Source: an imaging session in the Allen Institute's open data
# Somatostatin-labelled cells in visual cortex: most follow the pictures, two burst in the gaps

Eleven neurons, all carrying the genetic label of one inhibitory class and lying in one small patch of mouse primary visual cortex, divided an hour of vision very unevenly. Eight answered flashed pictures. They answered about two and a half times as strongly when the pupil was wide, and they answered the second flash of a new picture better than the first, especially after a reward.

Two others seemed, on average, to do almost nothing. In fact they produced signals as large as any in the task. Their rare bursts came in the blank gap between flashes, after particular pictures, when the pupil was small. When a film was shown afterwards, these two became the most repeatable cells in the field. The eleventh cell ignored the pictures and gave only occasional bursts.

I call the two groups picture cells and gap cells. The names describe behaviour in one session in one mouse, and are not established cell types.

## The circuit and the experiment

Somatostatin (Sst) interneurons are known from other work to collect excitation from nearby pyramidal cells and return inhibition, mainly to their dendrites. The synapses that excite them strengthen during repeated firing, so they favour sustained input. They inhibit, and are inhibited by, another class of interneuron, the VIP cells. They also change with experience: in layer 4 of visual cortex, Sst activity grows over days as a stimulus becomes familiar (Journal of Neuroscience, 2021, PMC8287992).

The cells here lay 275 µm deep, probably in lower layer 2/3, in a male mouse about six months old. They expressed the calcium indicator GCaMP6f and were imaged 31 times a second. Percentages of fluorescence below are rises above a resting level that is mostly background, so they understate true changes and compare only roughly between cells. They reflect firing indirectly, and single spikes were probably invisible.

The mouse watched one of eight natural pictures flash for 250 ms, with 500 ms of grey between flashes. It earned water by licking when the picture changed. About 3% of flashes were omitted. These pictures had been introduced after training and seen in five earlier sessions, so they were no longer new. Five minutes of grey came before and after the hour-long task, and ten showings of a 30-second film came last.

Two habits of this mouse matter. It hardly ran, exceeding 2 cm/s for only 3% of the task, so arousal can be seen largely apart from locomotion. It also gave up partway through. For 43 minutes it caught 80 of 96 changes, helped by guessing: it licked about every four seconds, and on 5 of 13 sham changes. After that it caught 8 of 101.

## Eight cells report which picture is on the screen

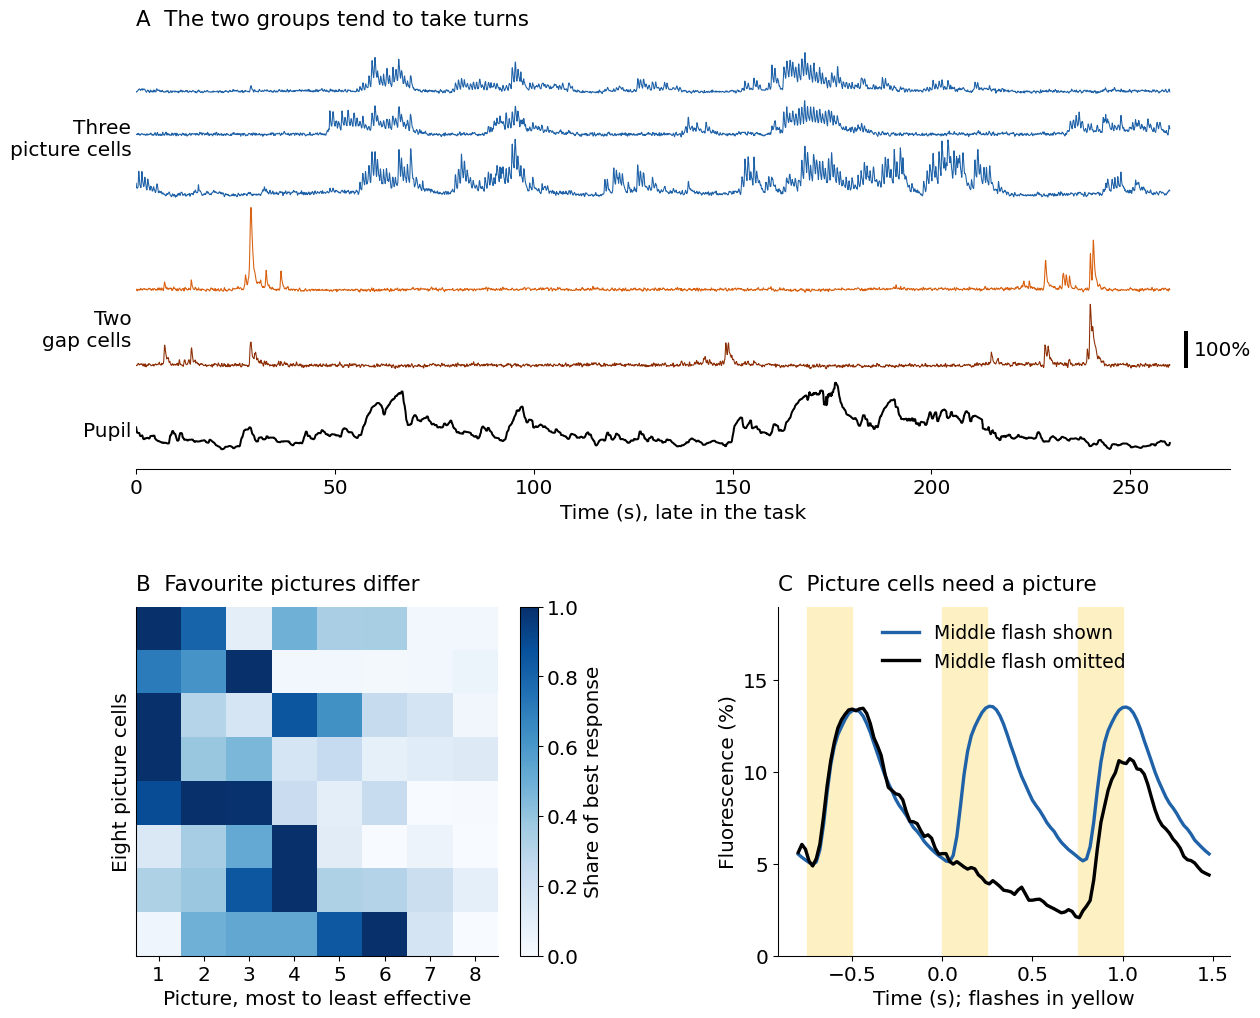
The picture cells began to respond 75 to 110 ms after a flash appeared. Three were strong, rising by 28–32% on an average flash of their best picture. The other five rose by 2–12%. All eight responses exceeded those obtained with scrambled flash times.

They were far from indiscriminate. Each cell gave more than half its best response to only one to four of the eight pictures, and four or five pictures were some cell's favourite (panel B), though favourites often shifted over the hour. The cells agreed more about what to ignore: the most effective picture raised the group by 12%, and the two least effective by about 1%. From a single flash, the eight cells identified the picture 52% of the time on held-out trials, against 12.5% by chance.

Without a picture they were nearly silent. When a flash was omitted their fluorescence simply kept falling (panel C), and the next flash evoked a rise of nearly ordinary size. Seven of the eight never sustained a level above 15% for a quarter of a second on the grey screen. The three strong cells spent about 30% of the task above that level.

The probable mechanism is local pooling. Each cell would sum a somewhat different set of pyramidal cells, and a picture with little effective structure in this part of the visual field would leave them all undriven. The amount of Sst inhibition in this patch should therefore depend heavily on what is being seen.

## Two cells burst in the gaps

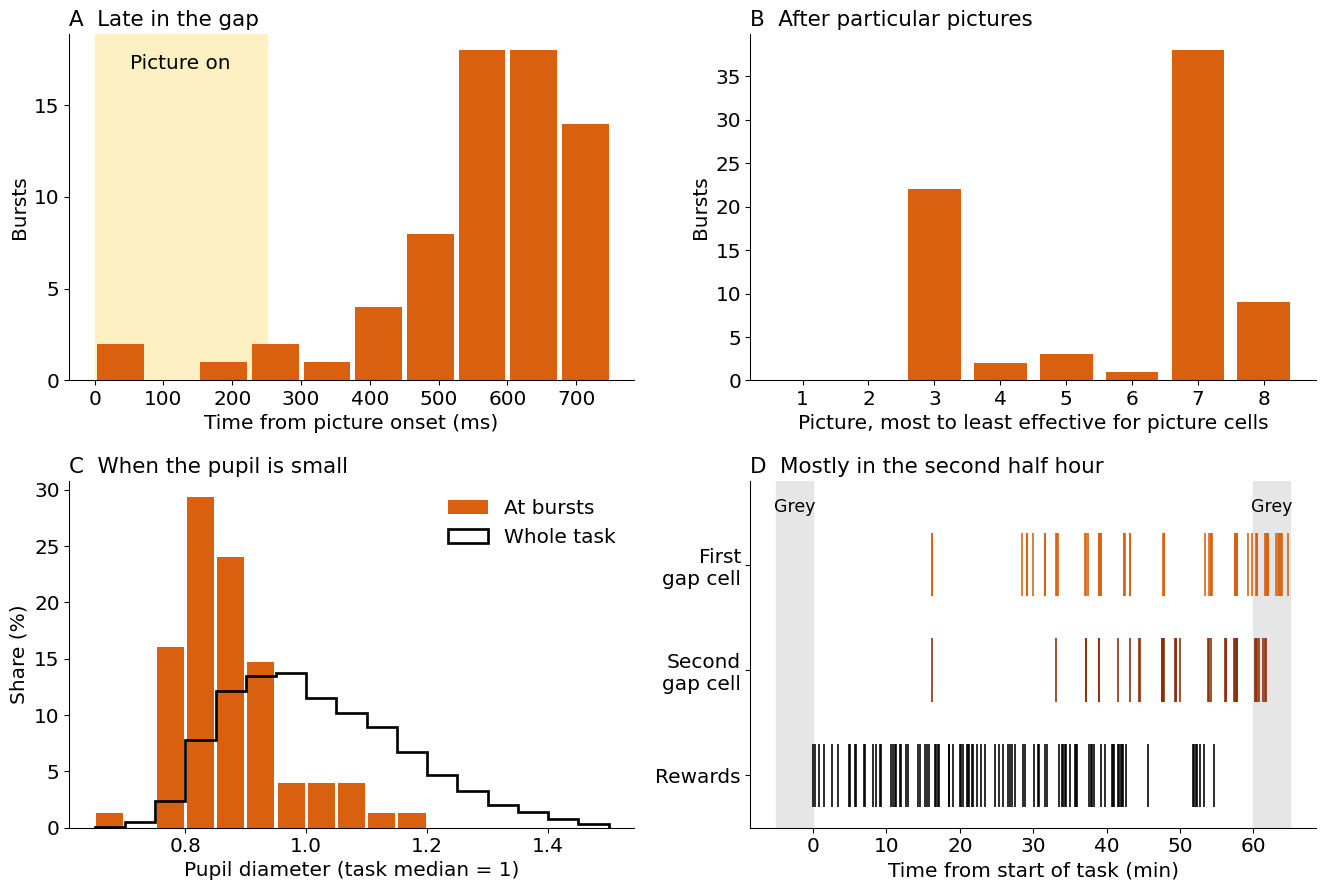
Neither gap cell rose by even 0.5%, on average, while any picture was on. Yet together they gave 75 bursts during the task, counting brief rises above 25%. A typical burst reached about 55%, and the largest, during an omitted flash, reached 250%. The bursts clustered into 24 episodes and mostly met three conditions.

First, they came late in the gap. Of the 68 bursts outside omissions, 58 rose in the last 300 ms before the next flash, and only three rose while a picture was on. The typical delay from the picture's disappearance was 350 ms.

Second, they followed particular pictures. Three pictures, which filled 36% of the task, accounted for 69 of the 75 bursts. The two pictures that best drove the picture cells accounted for none.

Third, they came when the pupil was small, and nearly always in a pause between licks. The pupil was below its median diameter for 67 of the 75 bursts, typically by 13%, and this held among flashes of the same picture. Neither the picture preference nor the pupil effect was matched in any of 2,000 time-shifted copies of the burst sequence.

The two cells also acted together. Of the second cell's 30 bursts, 14 fell within a second of a burst in the first, about twice the six or seven expected from their shared preferences. They lay four to five cell widths apart and may share input. Stray light is an unlikely explanation, since the surrounding tissue rose by only about 7% as much as the bursting cell. The eye was open and the wheel was still at every burst.

Only eight bursts occurred in the first half hour, against 67 in the second, and the reason is unclear. The three permissive pictures met a small pupil about equally often in the two halves (378 and 393 flashes), although pauses in licking grew longer. The two cells also brightened 1.7-fold and 3.3-fold over the session, perhaps by moving into focus. Allowing for picture, pupil, licking and brightness still left bursts three to four times as common in the second half. Giving up the task was not required: 31 bursts came before the mouse quit.

My guess is that the gap cells are released when inhibition from other cells lapses. That would explain why a weak picture, low arousal and a long gap all help. The three permissive pictures were also the three weakest for two of the strong picture cells. But one of them was the favourite of the third strong cell, so the gap cells do not simply mirror the whole group. An excitatory response to the disappearance of particular pictures, damped by arousal, would fit as well.

## Arousal multiplies the picture cells' responses

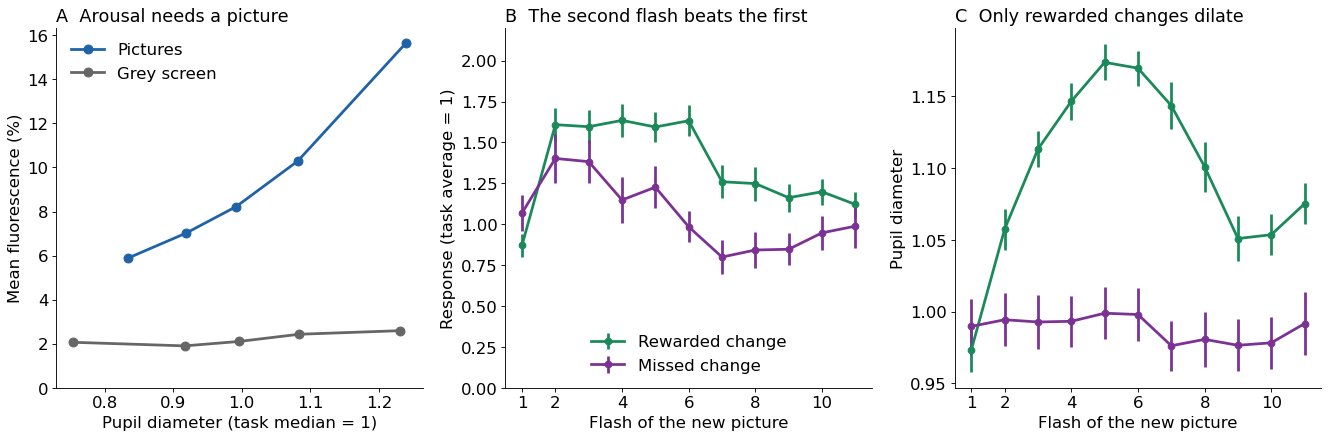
The same picture could evoke a large response or almost none, and the pupil partly indicated which to expect. Take the group's average response to each of the six effective pictures as 1. Responses averaged 0.65 in the fifth of flashes with the smallest pupil and 1.54 in the fifth with the largest. All eight cells changed in this direction, by roughly two- to threefold.

In fluorescence, which may exaggerate changes in firing, the effect was close to a pure multiplication. Across cells and pictures, wide-pupil responses were about 2.5 times the narrow-pupil responses, and the pattern of preferences was preserved (correlation 0.94). Picture identity became easier to read, rising from 38% to 66% correct.

Arousal alone did almost nothing detectable. Over the same range of pupil sizes, mean fluorescence climbed from 5.9% to 15.6% with the effective pictures, but only from 2.1% to 2.6% on grey, where about 2% is the noise floor (panel A). One strong cell was a partial exception, rising by about 8% during one bout of stepping on the grey screen.

Movement does not account for the effect. With the wheel still, no licking and no recent change of picture, responses still rose from 0.57 to 1.44. The relation also survived allowing for gaze, brain motion and time in the session, and it held both before and after the mouse quit. A wider pupil does admit more light. However, responses matched the pupil best 0.5 to 1 s later, as expected if both follow a common change of state and the iris is the slower to react.

Other work found that running raises Sst activity during visual stimulation but has little effect in darkness (eLife, 2016, PMC5030095), and that it boosts Sst responses to large stimuli (Neuron, 2018, PMC5946730). This session shows a similar dependence in an animal that is sitting still. The probable mechanism is that arousal strengthens the pyramidal input, or the Sst cells' sensitivity to it, without driving them enough by itself. A scheme in which arousal only suppresses Sst cells through VIP cells does not describe these eight, though it might describe the gap cells.

## Responses peak after the change, then fade

A new picture did not usually get its largest response when it first appeared. On the same scale, the first flash evoked 1.00 and the second 1.49. The second was larger on 74% of 144 changes, and the increase was statistically clear in seven of the eight cells.

Much of this went with reward (panels B and C above). After rewarded changes the pupil widened by about 20%, and responses jumped from 0.9 to 1.6 and stayed there through the sixth flash. After missed changes, with no water and a flat pupil, responses still rose from 1.07 to 1.40 (80 changes, p = 0.004). But the second flash won on only 60% of these, against 89% of rewarded changes.

A slower decline followed. In all 33 runs where an effective picture repeated at least 30 times, late responses were smaller than early ones. They halved, from 1.58 on flashes two to four to 0.79 some 15 to 22 seconds into the run. Nearly all these runs began with a reward, so waning arousal contributes, but after missed changes responses fell from 1.41 to 0.86 within about seven seconds while the pupil barely moved.

The indicator could exaggerate the initial rise, because it responds more steeply when calcium is already raised. Letting calcium fall during an omission shrank the next response by about a tenth, once the fading of earlier responses is allowed for, so this may explain part of it. The surrounding tissue, which should contain Sst axons and dendrites, showed no second-flash increase after misses.

A plausible account combines two processes. Input to the Sst cells facilitates over the first second, or they escape a brief suppression triggered by the change. Then the pyramidal cells that feed them adapt. Facilitation fits the finding that the three strong cells gave larger first responses when the previous picture had also driven them (27–35%, against 18–23%), although the indicator could contribute to that as well. Either way, the peak comes too late to shape the decision. The mouse typically licked 0.4 s after a change, before the second flash had appeared.

Over the hour there was no comparable collapse. Ten-minute averages stayed between 0.87 and 1.10. Responses early in a run did fall, from 1.59 in the first ten minutes to 1.24 in the last, but five picture cells brightened and three dimmed, so drift prevents calling this habituation.

## The picture cells fluctuate as one group

Once each picture's average effect was removed, the picture cells still rose and fell together from flash to flash. The mean correlation between pairs was 0.26. It was only 0.05 when the flash was omitted and little but noise remained, and 0.02 between picture cells and the other three cells. Distant pairs were about as correlated as close ones.

The pupil reveals only part of this common signal. During the most effective picture, the three strong cells correlated at 0.52 to 0.63. Allowing for pupil, gaze, movement, licking, repetition and time left 0.40 to 0.51. For every one of the eight cells, the other seven predicted held-out responses better than the pupil did. The source could be overlapping pyramidal input or changes of state that the pupil misses. Either would make inhibition swell and shrink across the whole patch at once.

These fluctuations also followed behaviour. Responses averaged 1.01 about a second after a lick and sank to 0.66 after three to four seconds without one. At a given time since the last lick, however, a weak response did not make the next lick more likely. Nor did the response to the change itself distinguish rewarded from missed changes (p = 0.7), although most misses came after the mouse had quit.

## A film shows that the gap cells are precise visual cells

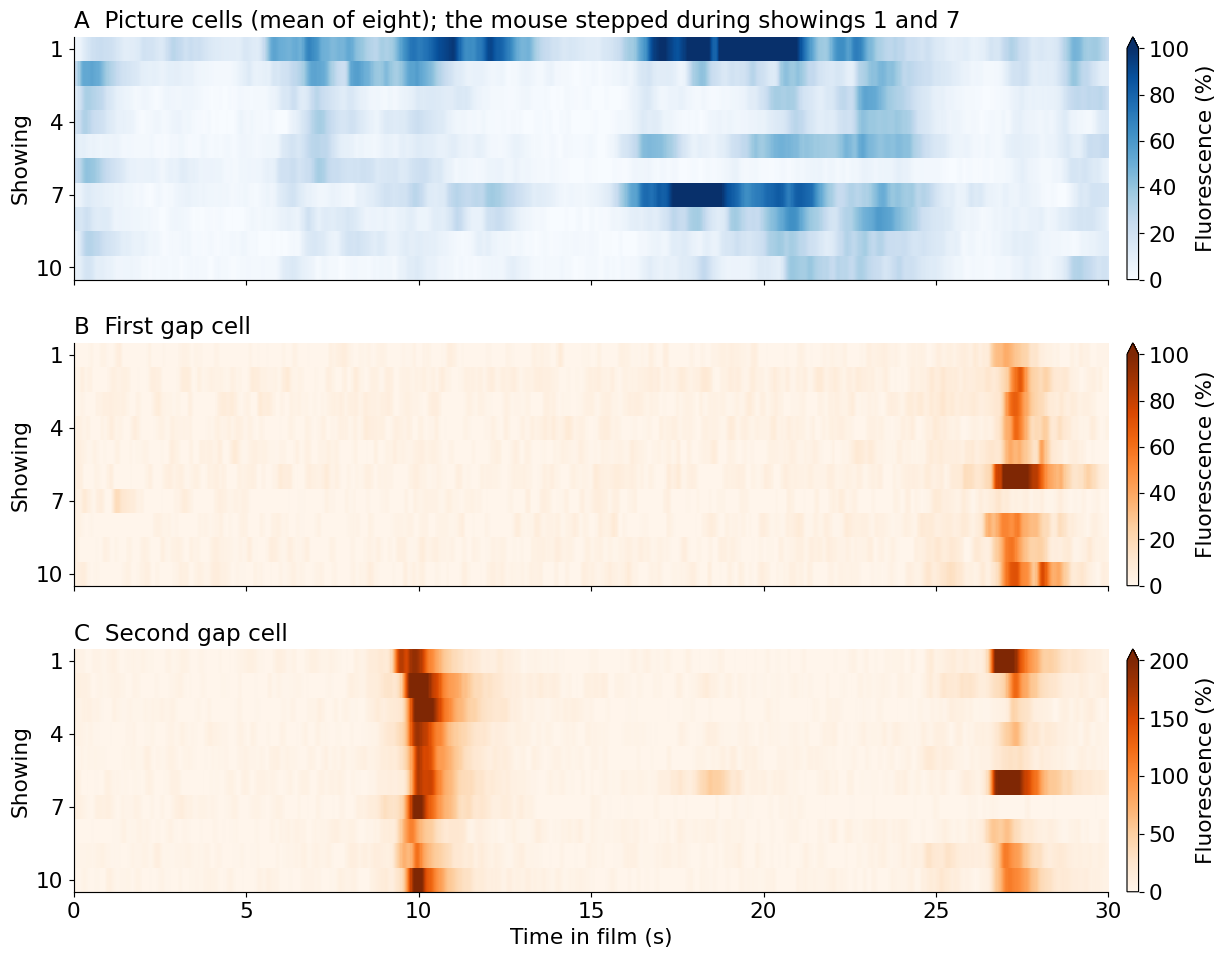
Each gap cell responded at only one or two moments of the film. Both burst near 27 s, just after a lull in the picture cells. The second also burst near 10 s on all ten showings, reaching 108–241%, with a peak time that varied by only about 90 ms. The average correlation between showings, a measure that favours a few large bursts, was 0.73 and 0.81 for the gap cells, against 0.24 to 0.57 for the picture cells.

The picture cells' response size kept changing. On the two showings when the mouse took steps, one of them the very first, they averaged three times their level on the other eight. On the sixth showing, the picture cells skipped a passage that usually drove them, and the gap cells then gave bursts of 188% and 240%; eye tracking mostly failed, so the eye may have been partly closed. On the seventh, the mouse was stepping at 27 s, and that burst vanished in both gap cells.

The film also limits the idea of simple opposition. On the first showing the picture cells were at their most active, yet the second gap cell gave both its bursts at full size, one of them during stepping. That cell, at least, probably has excitatory visual input of its own. And when the screen apparently went dark at the end, both gap cells became active, the second only briefly, while the picture cells stayed quiet. The first averaged 53% over the remaining 17 s. That single event hints at a preference for darkening or for the loss of pattern.

No cell, in the end, responded to nothing. Even the eleventh followed the film weakly (correlation 0.20, above the chance limit of 0.06) and rose by about 1.4 percentage points after omitted flashes. It also burst eight times on the opening grey screen and joined three of the gap cells' largest bursts. One picture cell that averaged only 12% for its best picture reached about 150% in the film. Eight still pictures give a poor measure of what an Sst cell can do.

## What the two groups might be

The picture cells behave much as conventional Sst cells are expected to. Their activity depends on the stimulus, grows with arousal, builds over a second and fades with repetition.

The identity of the gap cells is open. Molecular subtypes of interneuron in visual cortex are known to differ in their relation to brain state (Nature, 2022, PMC9279161). One Sst type, the long-range Sst-Chodl cell, is selectively active at low arousal (Nature, 2026, PMC13645642). But it makes up less than 1% of cortical inhibitory neurons, so finding two among eleven would be surprising. The gap cells were also silent during the opening grey screen, when they were dimmer and the pupil was at its smallest, yet gave 22 bursts during the closing one. A small pupil is therefore probably not enough. This mouse line also labels some parvalbumin interneurons, about 2–3% of labelled cells in these layers of visual cortex (Frontiers in Neural Circuits, 2013, PMC3857604), so the gap cells need not be Sst cells.

What the session shows is narrower. During the task, neighbouring cells with one genetic label were recruited by largely different pictures, in different parts of the flash cycle and at opposite ends of the arousal range. If the gap cells are inhibitory, a drop in arousal changes which cells inhibit this patch of cortex, as well as how strongly they do so.

